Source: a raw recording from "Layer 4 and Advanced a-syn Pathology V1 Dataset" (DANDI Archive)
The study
Alpha-synuclein preformed fibrils, which seed Lewy-like aggregates, were injected into mouse primary visual cortex (V1), and neuronal calcium was imaged there in vivo: in layer 4 at 3-6 months after injection, and in another mouse line at an advanced stage.

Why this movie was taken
It is one of many recordings collected to follow V1 activity; nobody chose it for what it shows, and it may be uneventful. Live Scnn1a-Cre:GCaMP8s mouse 1965, 3 months after injection; the file does not say whether it received fibrils or was a control. The run is labelled DG, read as drifting gratings; stimulus times are not stored. Two-photon imaging of GCaMP8s, targeted mainly to layer 4 excitatory neurons, which brightens when they fire and does not label aggregates. Left: fluorescence, fixed contrast. Right: same field, dF/F above each pixel's 30th percentile in the clip, 0% (black) to +129% (white); fine speckle is noise, embossed edges are tissue motion. Raw frames 813-1412 of 1500, at 10 per s, were averaged in fours: 150 frames, 0.4 s apart, 59.6 s. Rigidly aligned, smoothed and downsized, so brief events are blurred. Bleaching uncorrected; spatial scale not recorded; orientation may be rotated or mirrored.

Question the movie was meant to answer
Which cells, if any, change in calcium signal during the run, when, and are any changes shared between cells?

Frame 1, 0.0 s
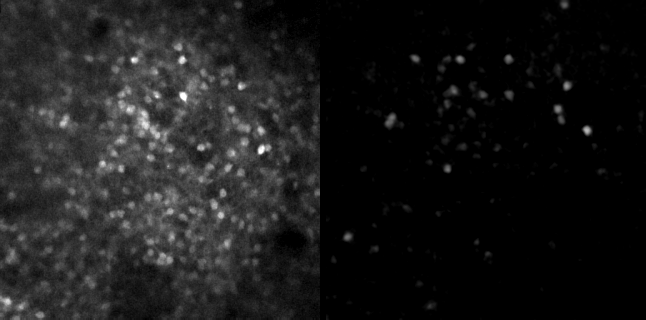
These are mostly layer 4 excitatory neurons of mouse V1, small and densely packed, the main cortical recipients of visual input from the thalamus. When one fires, calcium enters through voltage-gated channels and binds GCaMP8s, so the soma brightens and then fades as calcium is cleared. In other work, V1 neurons respond selectively to grating orientation and direction, so each drifting grating should recruit a scattered subset rather than the whole sheet. The study asks whether seeded alpha-synuclein pathology disturbs this activity; GCaMP8s cannot show aggregates, and this mouse's treatment is unknown.

At the start of this clip, already well into the run, a sparse minority is active. About a dozen somata stand clearly above their own low baseline, mostly in one half of the field, including a strongly active cell near an adjacent active pair, while many weaker neighbours are only slightly raised and most labelled cells are quiet. Brightness in the raw fluorescence also reflects indicator expression and resting calcium, so bright somata are not necessarily firing. The dark, cell-free patches are probably blood vessels or their shadows. The active cells could share a stimulus preference or be spontaneously active; one frame without stimulus times cannot distinguish these.

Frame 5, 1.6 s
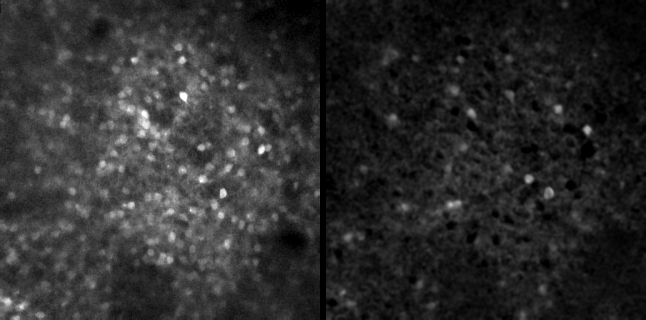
Within 0.8 s the first group of active neurons fades, consistent with firing slowing and calcium being cleared. Between 0.8 and 1.2 s the network then switches on more broadly. Diffuse GCaMP8s signal rises in the neuropil, the mesh of dendrites and axons, while many somata stay dark like holes within it, so many fine processes have gained calcium without most cell bodies responding.

A different, still sparse set of somata joins. Several are up by 1.2 s, and by 1.6 s an adjacent pair and two strongly active cells stand out in the previously quieter half. One shows a brighter rim, as expected if the indicator is excluded from its nucleus. A few earlier cells remain raised, including the strongest.

This abrupt, shared onset probably reflects a new grating, though an arousal change or movement could contribute. The rise is weaker in cell-poor regions, arguing against a uniform light leak; a focus shift could still contribute to bright-dark neighbours.

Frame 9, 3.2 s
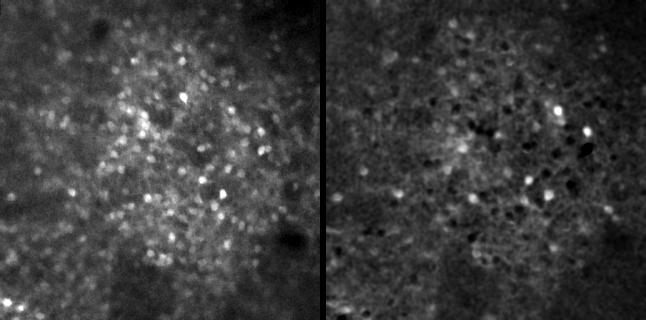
A small ensemble stays active while a second network-wide rise begins. Between 1.6 and 2.8 s, four strongly responding somata brighten further and stay high, so calcium entry is outpacing clearance; this suggests sustained firing, probably drive from a stimulus they share. The diffuse neuropil signal stays flat until 2.4 s and starts to climb only at 2.8 s, so the somatic build-up is not just neuropil contamination. A teardrop-shaped neuron joins more weakly at 2.4-2.8 s.

At 3.2 s the active set shifts. Neuropil rises across much of the field, most strongly around one newly active soma, and about 19 of 232 measured cells step up in the same 0.4 s, about twice the largest coincidence expected by chance, while many somata remain dark. The two members nearest the field's edge stay bright, the other two decline, and the teardrop cell and the earlier adjacent pair fade. This overlap with turnover could reflect a stimulus change reaching differently tuned cells, or an arousal-related input; slight tissue movement may exaggerate some local differences.

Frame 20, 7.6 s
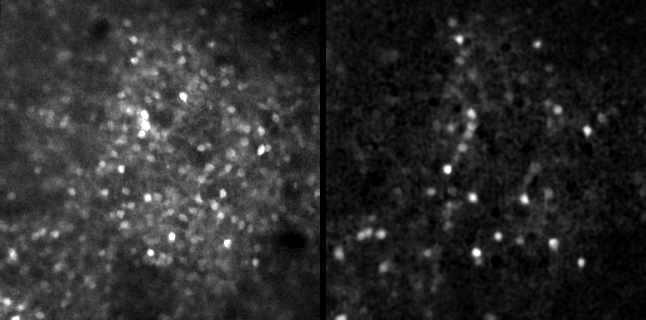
The network moves from widespread neuropil activity to sparse, strong firing in individual neurons. Neuropil peaks at 4.0-4.4 s, eases, rebounds briefly at 6.4 s around the neighbouring trio, then falls to less than half its peak by 7.6 s. Somatic recruitment is staggered: one cell brightens strongly by 4.0 s, and by 4.8 s several widely separated cells have switched on, joined by the neuron beside the one at the centre of the 3.2 s rise. Many of these stay bright for about 2-3 s while neuropil falls. In V1, jGCaMP8s usually loses half its signal within about 0.1-0.2 s after a stimulus (PMC10060165), so they probably keep spiking, and their signal is not neuropil spillover.

Recruitment continues as neuropil fades. The trio appears around 6.0 s, and by 7.6 s a short row of cells beside the central dark patch and scattered others have risen, while several of the 4.8 s responders weaken. The shared onset at 4.8 s suggests common stimulus drive, although a brief focus change at 4.4-4.8 s also darkens some quiet somata. The later cells could be differently tuned, slower or spontaneously active; without stimulus times these cannot be separated.

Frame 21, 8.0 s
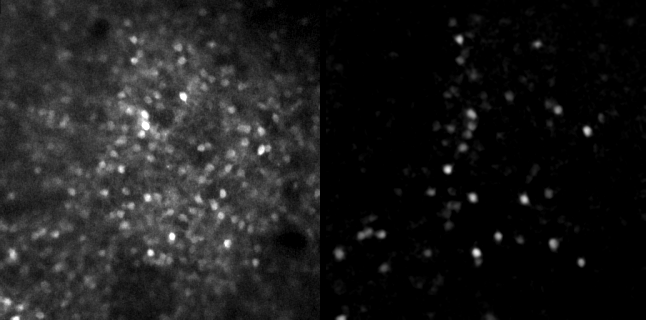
The same sparse ensemble stays active while the background signal around it collapses. Nearly every soma that was raised at 7.6 s is still raised: the row beside the central dark patch, the neighbouring trio and the scattered strong cells. Most are only modestly dimmer, and no strong new responder joins. Ongoing or very recent spiking could keep them up. One strong cell near the field's edge fades more than most, as does a faint pair in the middle, so these probably slowed or stopped firing earlier.

The remaining neuropil signal drops to or below its clip baseline within 0.4 s. The fall also spans cell-poor regions, but in proportion to their brightness, as expected if they carry scattered light from the same neuropil; a uniform light leak would take equal amounts everywhere. Somata also lose a smaller fraction than the neuropil around them, which a simple brightness change would not produce. The collapse therefore probably reports less activity in axons and dendrites, perhaps at a stimulus ending. Part of the small dimming shared by many somata comes from out-of-focus neuropil, so they need not all have fired less.

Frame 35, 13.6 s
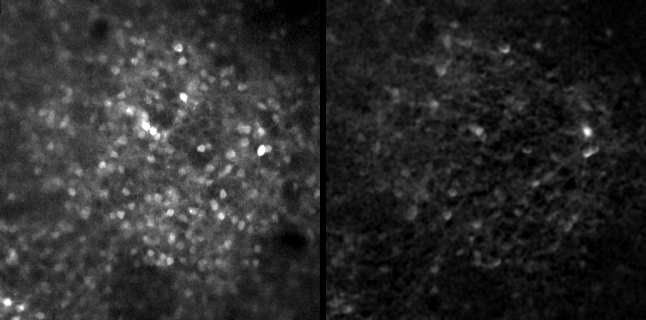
The shared ensemble fades out over seconds, leaving a few active neurons, while neuropil goes through another full rise and fall. Through 8.8 s the 8.0 s cells dim together but keep their relative strengths. By 10.0 s most have lost around half or more of their signal, the row beside the central dark patch included. This takes well over a second, against a typical jGCaMP8s half-decay of 0.1-0.2 s in V1 (PMC10060165), so spiking probably tapers rather than stops, perhaps because a common stimulus ended. The tissue drifts slightly in this interval, giving many somata one-sided bright edges, which may disguise weak cells.

Neuropil recovers from 9.6 s, stays up at 10.8-11.2 s, is gone again by 12.0 s, and rises once more at 13.2-13.6 s, each time recruiting few somata strongly. One neuron near the field's edge dims slightly by 10.0 s, then is strong again from 10.8 s to 13.6 s, probably firing repeatedly; the crescent on its bright neighbour is more likely motion. A neuron active at 8.0 s returns briefly at 12.8 s and is nearly gone by 13.6 s, so its activity is not locked to its former partners.

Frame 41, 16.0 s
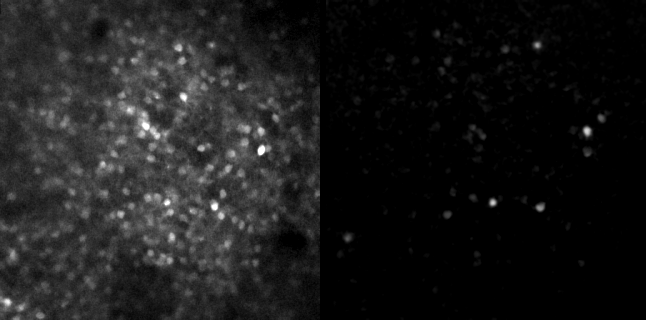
The network makes another diffuse rise, which hands over to a few strongly firing neurons. Neuropil signal grows to a peak at 14.8 s, with many somata dark within it. The row beside the central dark patch is modestly raised through 14.4 s, then fades.

Between 14.8 and 15.2 s, two separated neurons switch on together; one was barely visible before, the other only faintly raised. Both stay bright through 15.6 s and have lost around a third of their peak by 16.0 s. That is slower than the indicator alone would decay after one burst, so firing probably tapers. A few others rise more weakly around the same time, including one near the persistently active edge neuron. That neuron was already bright and stays so, so its drive is at least partly independent. Shared tuning could explain the paired onset, but so could coincidence.

By 16.0 s the background falls below baseline even in cell-poor regions, as at 8.0 s. Dim and bright tissue lose the same fraction, and somata lose less, so this is again best read as a real drop in neuropil activity seen directly and as scattered light. The bright neighbour's crescent now fills the soma, suggesting a weak real calcium rise as well as motion.

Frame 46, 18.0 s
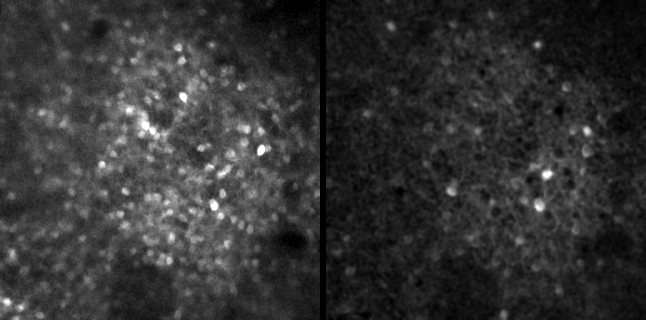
The network goes quiet, then launches another shared neuropil rise with a new, sparse set of firing neurons. From 16.0 to 17.2 s the surroundings stay at or below baseline while the active somata dim gradually, as expected if their spiking tapers. Neuropil rises field-wide at 17.6 s and further by 18.0 s, while many somata stay dark within it. Cell-poor patches rise less in absolute terms but by a similar or slightly larger fraction, as scattered neuropil light would. That favours widespread input to dendrites and axons, from a grating or an arousal change, over a light leak.

The two separated neurons that were bright together at 16.0 s now part ways: one fades into the background, while its partner rebounds strongly from 17.6 s, probably with fresh spikes. Their earlier coincidence is therefore weak evidence of shared tuning. Near the rebounding cell, a neuron faint at 17.6 s becomes the strongest responder by 18.0 s, and a more distant one also builds up. The persistent edge neuron dims until 17.2 s and brightens again at 17.6-18.0 s, but only about as much as the neuropil around it, so its own drive appears roughly steady. Its neighbour is again mostly a rim, so its calcium rise remains uncertain.

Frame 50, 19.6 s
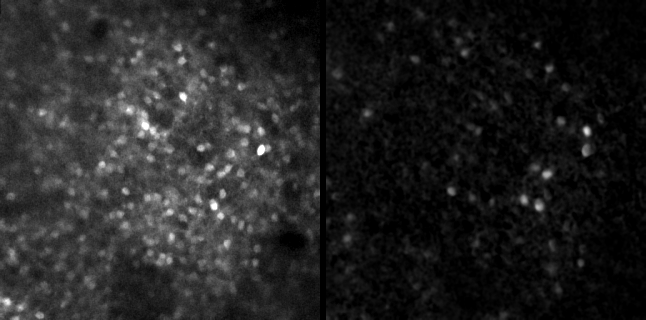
The neuropil rise proves brief, while firing passes between individual neurons. Neuropil stays high through 18.4 s, drops by 18.8 s and is low by 19.6 s. Shared input has probably ebbed; cell-poor patches dim by about the same fraction as the rest, as scattered neuropil light should.

The strongest neuron and the rebounding cell near it dim gradually, consistent with slower spiking. At 18.4-18.8 s a faint process extends from the strongest soma, probably a dendrite carrying calcium. The more distant cell peaks around 18.4-18.8 s and then fades.

Against this decline, the neuron beside the rebounding cell climbs steadily until it is similarly bright at 19.6 s, so it was probably recruited later and is not neuropil spillover. The persistent edge neuron holds nearly steady as the neuropil around it falls, which shows partly independent drive. Its neighbour fills in, strengthening the case for a real calcium rise, though uneven brightness leaves motion possible. A few scattered cells emerge weakly by 19.6 s.

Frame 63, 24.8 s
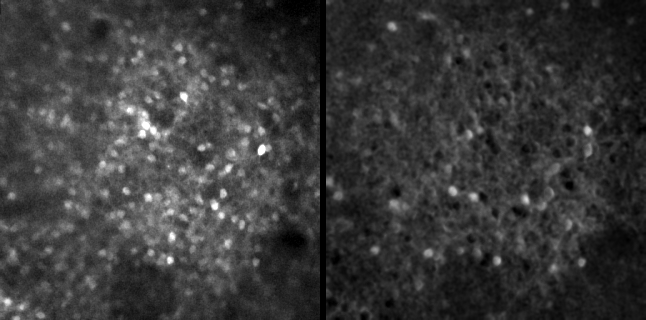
The network drops into a lull, turns over some of its active neurons, then makes another broad neuropil rise. The somata active at 19.6 s mostly keep their pattern but dim by 20.4 s as neuropil activity collapses around them, so tapering spiking and loss of out-of-focus neuropil light probably combine. The persistent edge neuron stays active throughout, while its neighbour fades to a rim.

A neuron beside the central dark patch starts by 21.2 s, peaks near 22.4 s and declines through 24.0 s; this resembles a burst of firing that tapers over about 2 s. Neuropil rises only weakly at 22.0-22.4 s. Another scattered neuron is active from 22.4 s, and one more flares at 24.0 s, so recruitment up to then is staggered rather than one shared onset.

By 24.8 s neuropil is raised across the field, with many somata dark within it, and about 14 scattered somata step up in the same 0.4 s, more than chance would give. One of the close pair active at 19.6 s rebounds while its partner is now mainly a rim. Widespread input, from a grating or arousal, fits; one-sided rims show that movement also contributes.

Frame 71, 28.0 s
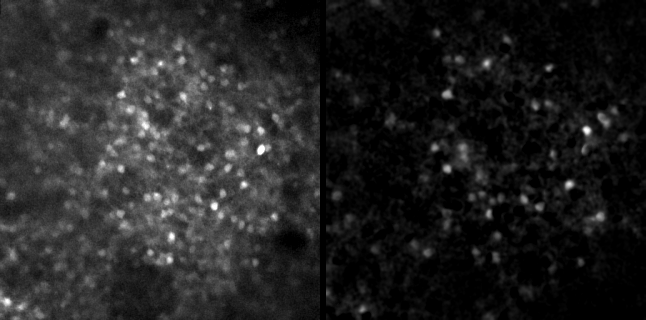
The broad neuropil rise now carries a staggered wave of somatic firing. Between 24.8 and 26.0 s, several widely separated neurons climb steeply: one beside an already active pair, two close together near the cell-poor patch, and one on the opposite side of the field. Another is bright by 26.0 s. Many are familiar: of the 46 cells active at 24.8-28.0 s, 19 were also active at 4.4-8.0 s, about twice the number expected by chance. A repeated grating or a recurring arousal state could recall them, although the tissue was displaced in a similar way both times. The active pair is already fading by 26.0 s, so the ensemble turns over rather than firing as a block.

Most of these cells then decline over about 2 s, consistent with tapering spiking. The 26.0 s arrival instead dips at 26.8 s and recovers by 27.6 s, perhaps a second burst. Late recruits include two neurons visible from 26.8 s and one flaring at 27.6 s, while the persistent edge neuron stays active throughout.

A diffuse local glow outlasts the wider neuropil signal, probably from active processes or an out-of-focus soma. At 27.2-28.0 s the tissue visibly blurs, and about a fifth of cells lose much of their contrast, so movement contributes to the dimming seen by 28.0 s.

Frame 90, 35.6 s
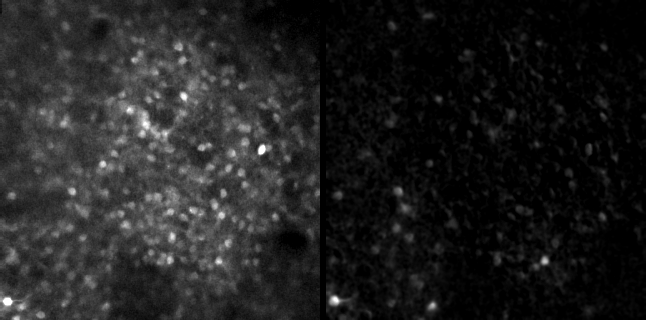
The layer 4 ensemble keeps turning over, then falls nearly silent before a different small group fires. At 28.4 s neuropil rises modestly and scattered somata join, including a strong cell far from the main group. A second rise peaks at 29.6 s, and by 30.4 s several others have brightened, one beside the central dark patch, while some 28.0 s cells weaken; staggered recruitment again fits differently tuned or independently driven neurons.

By 32.0 s the surroundings drop below baseline everywhere, and by 33.2 s only traces of somata remain. The edge neuron that had been active since the start tapers off from 29.6 s and reaches baseline around 35 s. Dim and bright tissue lose similar fractions, so the lull is probably a real fall in neuropil activity together with tapering spikes.

Neuropil rebounds at 34.0 s with few somatic responses, many of them one-sided rims from movement, then ebbs. A corner neuron switches on by 35.2 s, with thin bright processes radiating from it that are probably its dendrites. At 35.6 s it and two others are strongly active, while a small cluster that began at 34.4 s persists. The former ensemble stays near baseline even though the background has partly recovered, which supports a real loss of activity, although a shifted focal plane may hide some cells.

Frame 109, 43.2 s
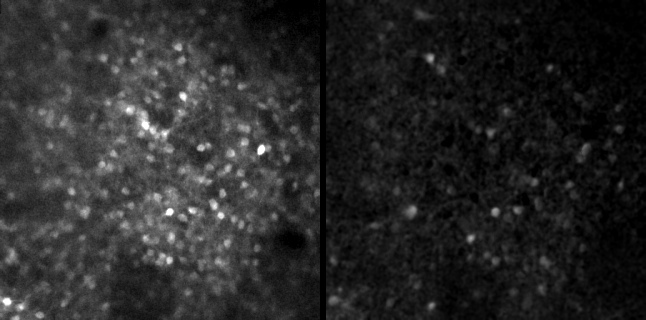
The network twice falls almost silent, and each time neuropil signal returns. By 36.4 s the field is near or below baseline, with the three strong neurons of 35.6 s still faintly visible. A weak neuropil rise at 38.0-38.4 s recruits few cells. The field collapses again at 40.8 s, before a slightly stronger rise at 42.0 s. Neuropil has now been alternating on a beat of about 4 s, with lows near 8.4, 12.0, 16.8, 20.4, 32.8, 36.4 and 40.8 s, which fits regular grating presentations. Light from a stimulus screen is an unlikely source, because it would add the same amount everywhere, whereas dim vessel-like patches and bright tissue change by the same fraction.

The neurons do not all follow it. Of the three, one is weak by 38.0 s, the corner neuron dips at 36.8 s and partly returns at 38.4 s, and the third, near the field's edge, is strongest at 39.2 s, then fades. At 42.0 s a scattered new ensemble appears. As neuropil ebbs by 43.2 s, several members stay bright, one brightens further and another fades, so shared input probably drives differently timed somatic responses.

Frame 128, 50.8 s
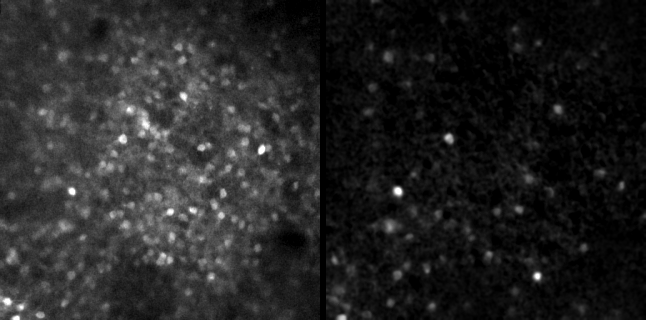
The network passes through two more background collapses, and between them firing moves to new neurons. By 44.4 s only a few of the 43.2 s cells stand above baseline. Neuropil returns at 45.6 s with a new central soma and a tight cluster within a local glow, probably active processes or out-of-focus cells. By 47.2 s that soma has faded and the cluster is weakening, while an adjacent pair and several scattered cells have joined.

Three somata are strong at 48.4 s and still visible through the near-black collapse at 49.6 s. By 50.8 s two of them are very bright, suggesting renewed spiking, while the third has faded even though the background has partly recovered, so these cells are not simply following field-wide brightness. Another neuron near the central dark patch switches on by 50.8 s, but the row beside that patch looks dimmer in raw fluorescence, so a focus shift may contribute.

The collapses loosely continue the earlier rhythm, but less evenly, so regular stimulus timing remains unproven.

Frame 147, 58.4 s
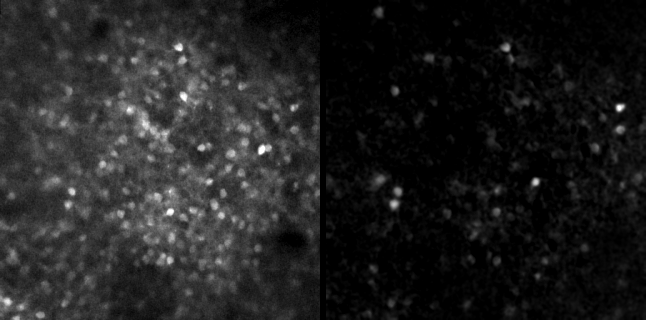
Firing passes from the 50.8 s neurons to a new sparse set while neuropil activity collapses twice more. The strongest neuron fades slowly, with a small revival as neuropil peaks at 55.2 s; the decline outlasts the usual GCaMP8s decay, so its spiking probably tapers. The other bright neuron falls by more than half at 52.4 s, then partly recovers at 53.6 s and again at 55.2 s, so it probably fires afresh. A neuron that was weak at 50.8 s climbs by 51.6 s while the background is falling, dips with the 52.4 s collapse, and peaks at 53.6 s, which suggests two bursts.

At 55.2 s neuropil makes its strongest rise of this interval, and the strongest neuron gains an active partner beside it; a neuron near the field's edge is up by 55.6 s. In the near-black field at 56.4-56.8 s the partner almost disappears while the edge neuron remains visible.

Then, as neuropil returns at 57.6 s, these two jump up together with a second edge neuron and two separated cells, part of about 14 cells that start within 0.4 s, more than chance would give. The partner now exceeds the older cell. One of the separated cells had already been active at 54.4 s and faded before this. Such a shared onset points to a common trigger, perhaps a new stimulus, acting on cells with different histories.

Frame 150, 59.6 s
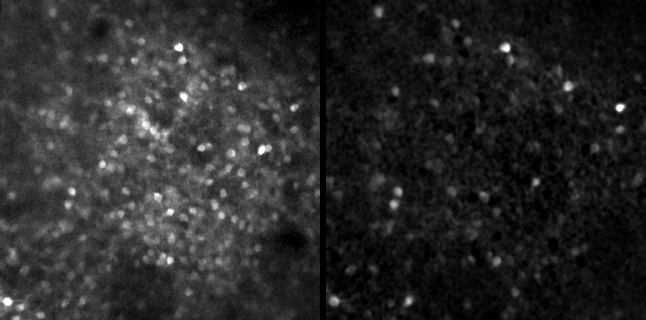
The network ends the clip with another modest neuropil rise and a few newly recruited neurons. The diffuse signal grows through 58.8 s and stays raised at 59.2-59.6 s with many somata dark within it, consistent with widespread input to axons and dendrites, although dark cell-shaped spots and rims suggest some focus shift too.

One neuron, faint at 58.4 s, climbs steadily to strong by 59.6 s, so its calcium entry is outpacing clearance. Two cells near a corner switch on together by 59.2 s and stay up, probably with fresh spiking. Another already active soma strengthens, with thin processes beside it that are probably its dendrites. Meanwhile an isolated neuron fades despite the rising background, and one of two active edge neurons weakens while the other stays strong, indicating separate drive.

Across the clip, neuropil rose and fell across the field on a beat of about 4 s, in proportion to local brightness, which fits shared input better than stray light. Somatic firing was sparse and changed membership, but starts tended to fall in the rising part of the beat, and many cells active at 4-8 s fired again at 25-31 s. Regular gratings are the likeliest pacemaker, although tuning remains untested here.

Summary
Layer 4 excitatory neurons receive thalamic visual input; firing admits calcium, which brightens GCaMP8s until it is cleared. Throughout the minute, a sparse minority of somata was active, at most about an eighth of 232 measured cells at once, while most stayed near baseline. The active set kept changing. A scattered group at 0.0 s gave way to others by 1.6 s, and a larger ensemble built up from 3.2 s, was still active at 8.0 s, and tapered over the next few seconds. Smaller groups followed at 15-20 s. A second large wave at 25-31 s reused many of the 4-8 s cells, then came a near-silence at 33.2 s and mostly different cells from 35.6 s to the end. One edge neuron was active continuously for about 30 s, then tapered to baseline by about 35 s and stayed there. Neuropil signal rose and fell across the field on a beat of about 4 s, with its two largest rises at 3-7 s and 25-27 s. Dim and bright tissue changed by the same fraction, and somata changed less than the neuropil around them, so these swings probably report widespread input rather than stray light. Tissue movement complicates 4.4-4.8 s, 10-15 s and especially 27.2-28.0 s.

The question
Largely answered for what changes and when, but not for why. Many individual neurons clearly change: compare 0.0, 8.0, 19.6, 35.6 and 59.6 s, where the strong somata differ markedly. Some changes are shared. About 19 cells start together at 3.2 s and 14 each at 24.8 and 57.6 s, against a chance maximum of about 9, and the 8.0 s ensemble fades together. Somatic starts also cluster in phase with the 4 s beat more than shuffled cells do. Neuropil changes are broader still. Sharing is incomplete, however: two cells that start together at 15.2 s part by 18.0 s, and the edge neuron holds steady at 18.4-19.2 s while neuropil falls. Motion blurs the line between common firing and artefact in the intervals named. Without stimulus times, grating tuning cannot be assessed, and nothing here shows an effect of alpha-synuclein.

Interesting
1. The edge neuron stays active across several neuropil rises and collapses for 30 s, then falls silent. It may be broadly tuned, persistently driven or unusually excitable. I am confident of the activity, but not of its cause; a focus shift could hide it later. Test with repeated gratings, blank screens and volumetric imaging; post-mortem staining could check for aggregates.

2. The 4-8 s ensemble returns at 25-31 s: 19 cells are shared between 4.4-8.0 and 24.8-28.0 s where about 9 would be expected, and 21 with 28.4-31.2 s. A repeated grating direction or a bout of arousal could recall it. Confidence is moderate, because the tissue was displaced similarly in both epochs, although the match holds between sharp frames. Test with trial-aligned correlations, running and pupil signals.

3. The field-wide swings have a period of 4.0 s. The same period and nearly the same phase, counted from the start of recording, appear in three of four other runs compared, and the joint alignment is unlikely by chance (about 1 in 200). A fixed stimulus schedule is the likeliest cause; in layer 2/3, neuropil responds to gratings more reliably than somata do (PMC5519560). Confidence in a stimulus-locked neural origin is moderate. Test with the stimulus log, and image a calcium-insensitive fluorophore alongside GCaMP8s.

